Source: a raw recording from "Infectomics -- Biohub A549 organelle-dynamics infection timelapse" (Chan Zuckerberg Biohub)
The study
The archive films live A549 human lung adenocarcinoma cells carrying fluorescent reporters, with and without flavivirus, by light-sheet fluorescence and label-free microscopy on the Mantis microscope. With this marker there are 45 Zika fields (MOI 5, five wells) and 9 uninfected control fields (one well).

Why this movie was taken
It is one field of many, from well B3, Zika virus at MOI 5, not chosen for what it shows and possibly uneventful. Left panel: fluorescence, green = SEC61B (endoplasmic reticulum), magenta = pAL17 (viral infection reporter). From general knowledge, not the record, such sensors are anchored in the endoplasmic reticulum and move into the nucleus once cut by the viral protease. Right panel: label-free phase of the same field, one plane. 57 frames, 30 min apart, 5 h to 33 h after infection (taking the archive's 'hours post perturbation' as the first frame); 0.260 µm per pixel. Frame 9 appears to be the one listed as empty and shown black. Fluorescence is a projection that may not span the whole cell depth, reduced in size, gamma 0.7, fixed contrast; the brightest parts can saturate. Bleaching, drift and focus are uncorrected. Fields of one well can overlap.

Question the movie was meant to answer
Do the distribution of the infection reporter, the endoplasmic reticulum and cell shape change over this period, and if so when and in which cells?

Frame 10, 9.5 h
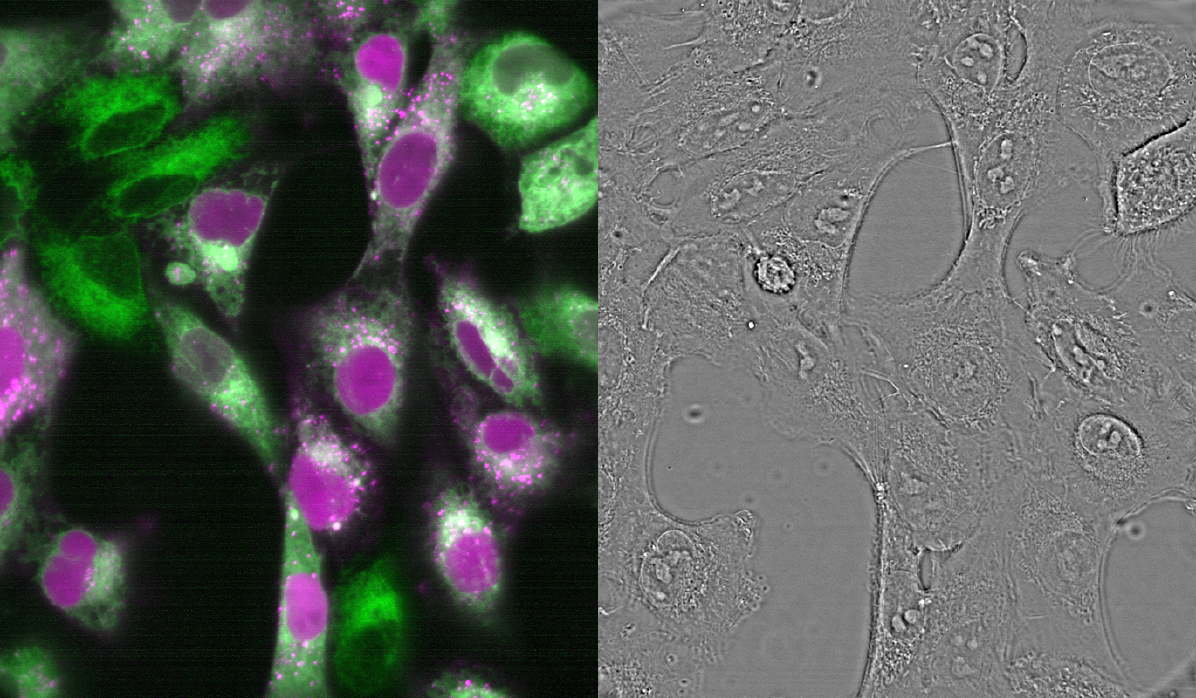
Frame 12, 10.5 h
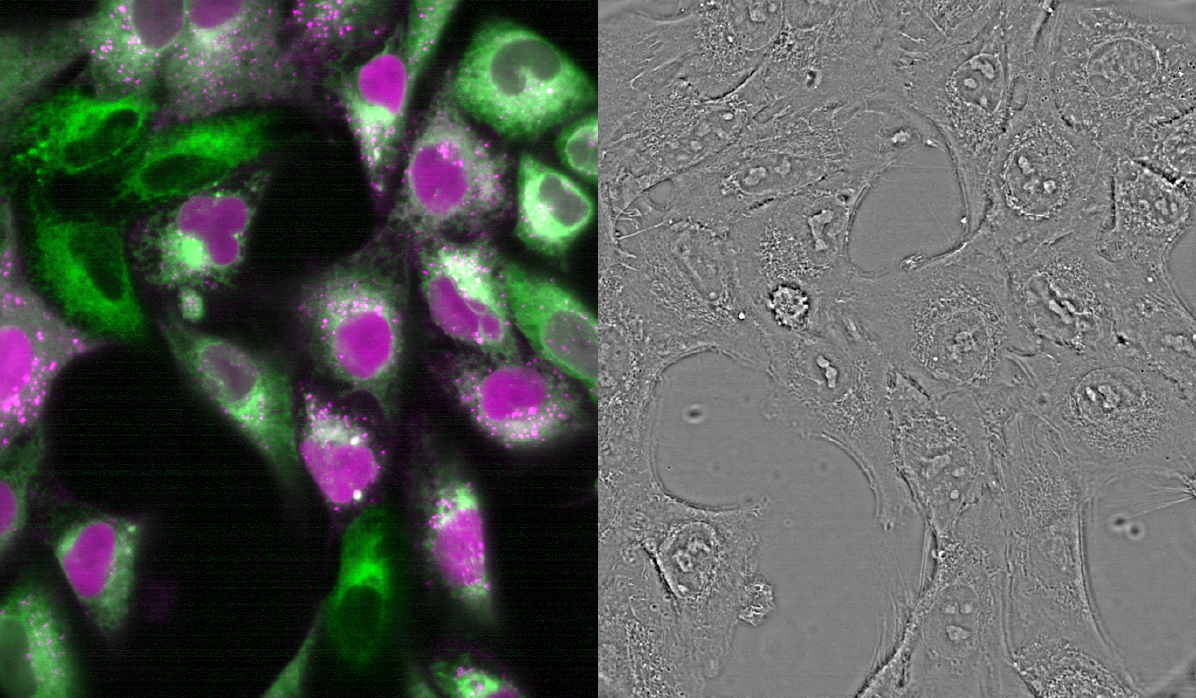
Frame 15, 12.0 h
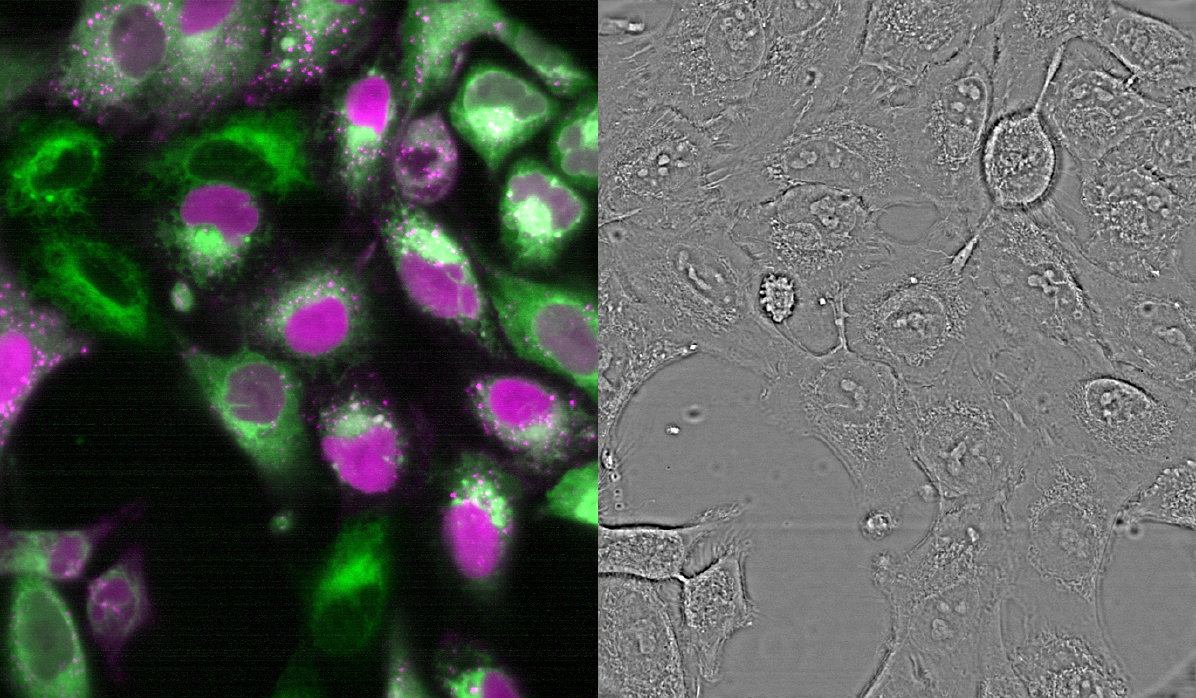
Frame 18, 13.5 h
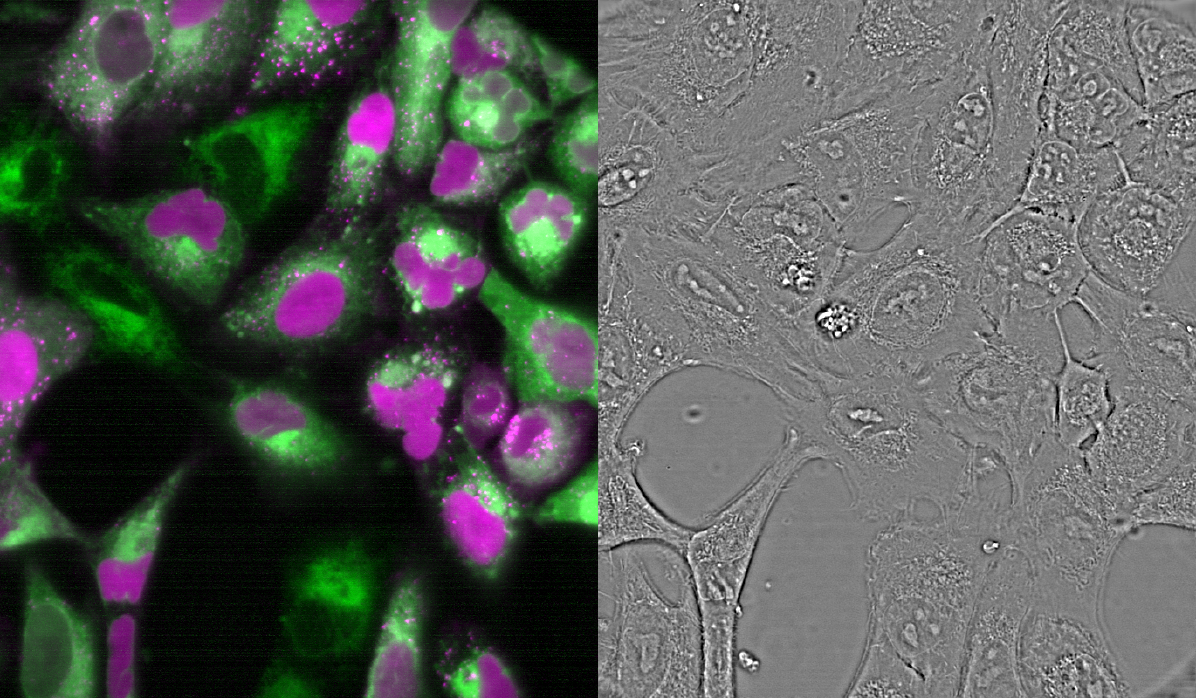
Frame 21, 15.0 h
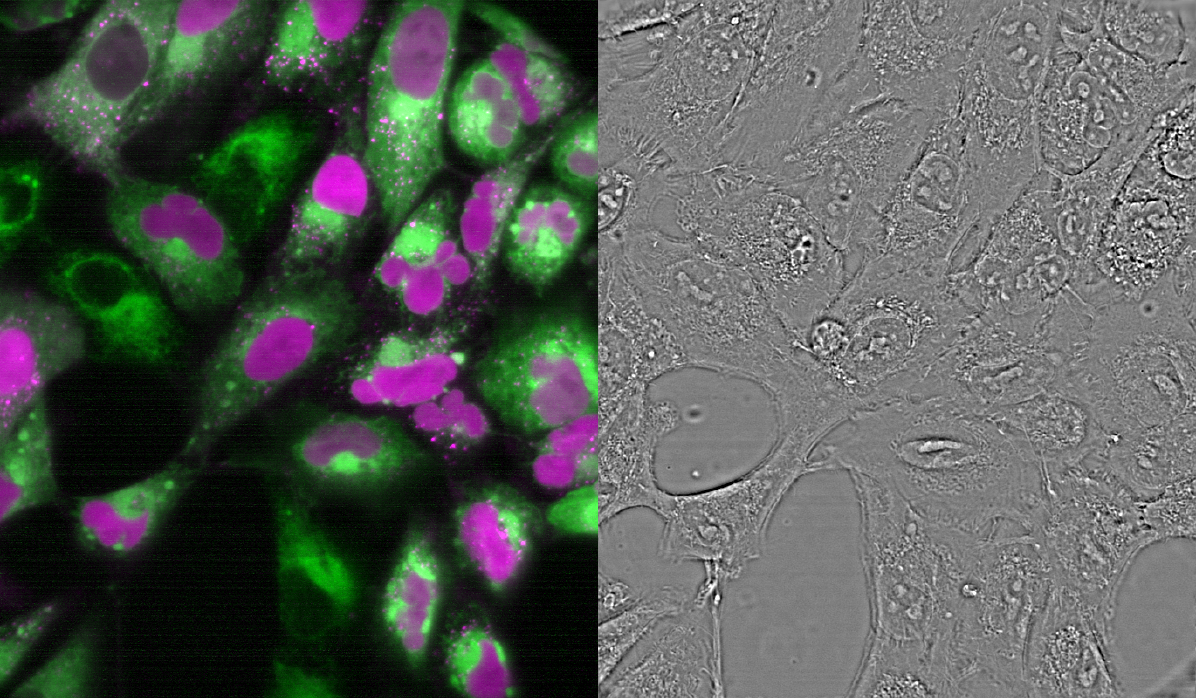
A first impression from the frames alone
An early shifter that never compacts its ER, loses nuclear reporter and outlives most neighbours. This cell gave the clearest early ER-to-nucleus shift (about 0.6 to 1.1 by 9.5 h and 1.6 by 12 h, from the notes). It then keeps a smooth nucleus and a fine, weak, reticular SEC61B network with no juxtanuclear ball, and is alive at 33 h. Its nuclear reporter fades steadily from about 17 h to a dim level by the end, while nuclei beside it stay bright, so global bleaching is a poor explanation. Flattening and thinning could explain part of the fading. Otherwise new reporter is no longer made or released, and old reporter is turned over. Reporter shift, ER compaction and death would then be separable, and this may be an infection that stalled, was restrained by innate defence, or replicates without a large compartment. The notes follow its shift but not this outcome.

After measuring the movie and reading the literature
One infected cell's faint ER mass spreads out
One cell in a Zika-infected well moved its infection reporter into the nucleus early, gathered its endoplasmic reticulum only into a faint haze that later spread out into strands, lost most of its reporter over 20 hours, and was still alive when filming ended.

This is one cell, and nothing filmed reports virus directly. Whether its infection stalled, and why its reporter faded, could not be tested. A test of the wider idea failed: in 50 blind-scored living tracks, fading was not tied to lack of an ER ball (35 with, 15 without; p=0.42).

What is seen is fairly clear. The cell can be followed from 9.5 to 33 h, with part of its nucleus hidden at 28.5-31 h. Nuclear reporter peaks at 12.5 h and falls 5.8-fold; multiplied by area it falls 7.4-fold while the area shrinks. About two-fold of this is shared by the whole field and by the uninfected control. Of 55 other nuclear tracks in five Zika movies, 3 fade faster; two are dead bodies and one is a cell with an ER ball. Reporter around the nucleus drains as well, so cut-off of supply followed by turnover is the likeliest account. Published abstracts disagree on whether Zika arrests translation.

The claim that the ER never compacts holds only for a dense ball. A soft SEC61B haze builds beside the nucleus at about 15.5-19 h, lies against an indented nucleus, and spreads by about 27 h into visible strands. Near-nucleus signal goes 47, 80, then 36 while field-wide green stays level. Fine texture falls and rises but not smoothly, and noise adds to the late rise. The cell spreads during this time. A flattening cell in a projection of limited depth could turn a thick ER region into a thin resolved one, with no membrane gathering ever undone. The full stack would decide. At 33 h the cell is spread with visible nucleoli; how many neighbours it outlived was not counted.

Repeats are thin. One B4 cell fades from 127 to 49, shows weak ER lumps at about 17-22 h, then an even ER, without the strand network. A second B4 cell fades but ends with a dim ER mass. These were chosen for fast fading, so they give no frequency. The other Zika movies were not followed cell by cell.

The record has no paper. The nearest paper opened, PMC10754076, shows Zika drawing ER into perinuclear compartments; PMC9640912 shows reporter shift with rising ER signal in dengue. The passages read describe no spontaneous spreading of the gathered ER. What remains new is a single well-tracked cell and one looser match: a lead for staining and stack inspection, not a demonstrated class.

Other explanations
1. Bleaching or waning expression: shown, about 2-fold field-wide with the control included; contributes, but half of the 55 other tracks fade no faster than -0.018/h. Sole cause 10-15%. No control nuclear decay rate is available: only 1 control track qualified.
2. Cell flattening: for the nuclear fading, opposed by shrinking area and falling area x mean, 5-10%, if the projection sums or averages the full depth; for the ER haze a serious rival, about 35%, since the cell spreads as the haze thins.
3. Limited projection depth or focus: could hide an ER mass or change apparent texture; not excluded, 15%.
4. Identity switch at frames 47-53: 5%.
5. Infection stalled or restrained by innate defence: compatible, untested, 10-15%.
6. Protease lost while reporter synthesis goes on: perinuclear reporter should rise; it falls. Not supported.

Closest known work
Nearest opened: PMC10754076 (keyword passages): Zika gathers ER clusters that grow, merge and converge beside the nucleus. Same: juxtanuclear ER gathering. Differs: passages read describe convergence only; the abstract says compounds can disrupt formation. Not read in full.
PMC9640912 (opened): FlavER protease reporter, dengue in U2OS, filmed about 20-24 h. Same: reporter enters the nucleus from about 8 h and ER signal rises with it. Differs: mostly averages; the passages read report no later reporter loss and no cell whose ER gathering spreads out.
PMC13517270 (opened by keyword): Zika NS3 and compartment-like structures; the words searched gave no passage on reversal.
Abstracts only: PMC5225315 and PMC10653888, PMC5826272, wide cell-to-cell differences in viral RNA.
Left as new: one tracked cell, with one similar cell in B4, whose weak ER gathering spreads out while it lives and its reporter decays. Absence from print is not established.

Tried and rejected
Fading as a mark of cells lacking an ER ball: not supported (p=0.42). Flattening as sole cause of nuclear fading: not supported. Bleaching as sole cause: not supported. LIMITS: tracks are automatic, fragmented and favour bright nuclei; five were dead bodies. Blind scoring was by one scorer, from two crops per track, and I recognised the target, which was left out of the test; late-infected, rising cells remain in both groups. The ER profile uses a fixed upward sector and its far zone can include neighbours; texture divided by a falling mean is raised by noise, so the strands rest mainly on the pictures. Total SEC61B of the cell was not measured. My first draft's title said 'before death': the cell does not die in the film.

